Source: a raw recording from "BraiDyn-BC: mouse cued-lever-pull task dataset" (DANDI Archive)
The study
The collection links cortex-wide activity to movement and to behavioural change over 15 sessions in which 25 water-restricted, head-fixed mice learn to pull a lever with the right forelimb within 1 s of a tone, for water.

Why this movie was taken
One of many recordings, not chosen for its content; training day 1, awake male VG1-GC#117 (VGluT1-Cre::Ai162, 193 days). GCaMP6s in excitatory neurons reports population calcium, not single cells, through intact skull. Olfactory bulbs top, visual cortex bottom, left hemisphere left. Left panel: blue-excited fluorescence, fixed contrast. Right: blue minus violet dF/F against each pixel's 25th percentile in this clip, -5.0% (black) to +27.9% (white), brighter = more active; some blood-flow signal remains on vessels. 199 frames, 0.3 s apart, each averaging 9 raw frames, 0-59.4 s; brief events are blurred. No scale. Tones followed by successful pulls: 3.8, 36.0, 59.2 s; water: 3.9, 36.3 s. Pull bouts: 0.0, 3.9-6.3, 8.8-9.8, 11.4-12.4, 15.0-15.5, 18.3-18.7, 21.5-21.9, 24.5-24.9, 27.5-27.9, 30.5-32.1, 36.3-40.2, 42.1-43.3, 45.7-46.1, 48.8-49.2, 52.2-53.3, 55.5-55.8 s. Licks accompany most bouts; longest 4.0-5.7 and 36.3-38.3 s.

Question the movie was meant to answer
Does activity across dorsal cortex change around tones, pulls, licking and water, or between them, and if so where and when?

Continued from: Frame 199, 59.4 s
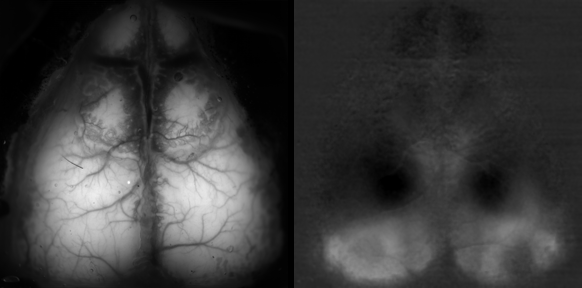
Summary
Excitatory neurons across dorsal cortex alternate between quiet and shared activation on both sides, largely following the mouse's roughly 3 s pulling rhythm. Callosal connections and arousal inputs probably couple the hemispheres, while limb and orofacial feedback shapes the regional pattern. Most surges became strong within about 0.3 s after pull onset (42.3, 52.5 s). At 24.3 s one was large as the pull was only starting, and at 36.0 s one accompanied the tone and climbed to the strongest frontal activity of the clip at 36.3 s, with the rewarded pull. During longer pulls, activity shifted into limb somatosensory cortex, with left foci at 31.8, 43.2 and 53.1-53.4 s that fit right-limb feedback, although the 55.8-56.4 s surge was stronger on the right. Limb-trunk activity rose and fell with body movement (r about 0.85 across 2 s averages). Visual cortex often joined late, near the end of long pulls (31.8, 40.2, 53.4 s), as frontal cortex was shutting down. Quiet periods had structure: paired limb-trunk dips (24.0, 35.7, 51.6, 59.4 s), a retrosplenial rise (23.4 s) and visual bursts (57.6 s left, 59.1 s both sides). The olfactory bulbs brightened after the cortex, trailing limb cortex by about 0.3-0.6 s.

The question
Partly. Activity clearly changes around pulls and also between them. Broad frontal and somatosensory surges accompany pulls (12.6, 27.6, 31.8, 42.6, 53.1 s), including untoned, unrewarded ones, so neither tone nor water is needed. Between pulls, limb-trunk cortex dips (24.0, 35.7 s) and visual cortex activates alone (57.6, 59.1 s), beginning before the 59.2 s tone. Tone effects remain unresolved: the 36.0 s surge overlaps movement initiation, and at 59.4 s frontal cortex stays near baseline, though a later response could be missed. In four other recordings of the dataset, missed tones were followed by frontal changes averaging only a few percent at most. Licking and water cannot be separated from pulling (4.5, 36.9 s); lateral frontal activity had weakened by 37.8 s despite continued licking. Three tones, 0.3 s averaging and residual blood signal limit timing and cause.

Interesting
1. Mirror-placed limb-trunk cortex dips while the mouse is between pulls, often deeper on the left but not always (51.6, 54.3 s). The deep dips at 34-36 and 58-60 s came with almost no body movement, fitting quiet limbs or local inhibition, but an equally still period at 44-46 s had none. The dips also appear in the uncorrected fluorescence, though the blood correction deepens some of them. I am confident of the pattern and fairly confident that it is neuronal. Body video, interneuron imaging and a calcium-insensitive fluorophore control would test this.

2. Visual cortex bursts on both sides at 59.1 s while limb-trunk cortex is quiet, then fades unevenly by 59.4 s, perhaps with primary visual cortex leading higher areas. The burst is clear; its cause and that order are uncertain. Eye and pupil tracking, retinotopic mapping and recording in darkness at full frame rate could help.

3. The olfactory bulbs peak after most pulls, as frontal cortex is already fading (10.5, 19.5, 32.4, 50.1-50.7 s), and are low as surges begin (18.6, 36.0 s). Sniffing or neuromodulation that follows movement could produce this delay. I am fairly sure of the lag but not of its cause; respiration recording with odour-controlled air would test it.

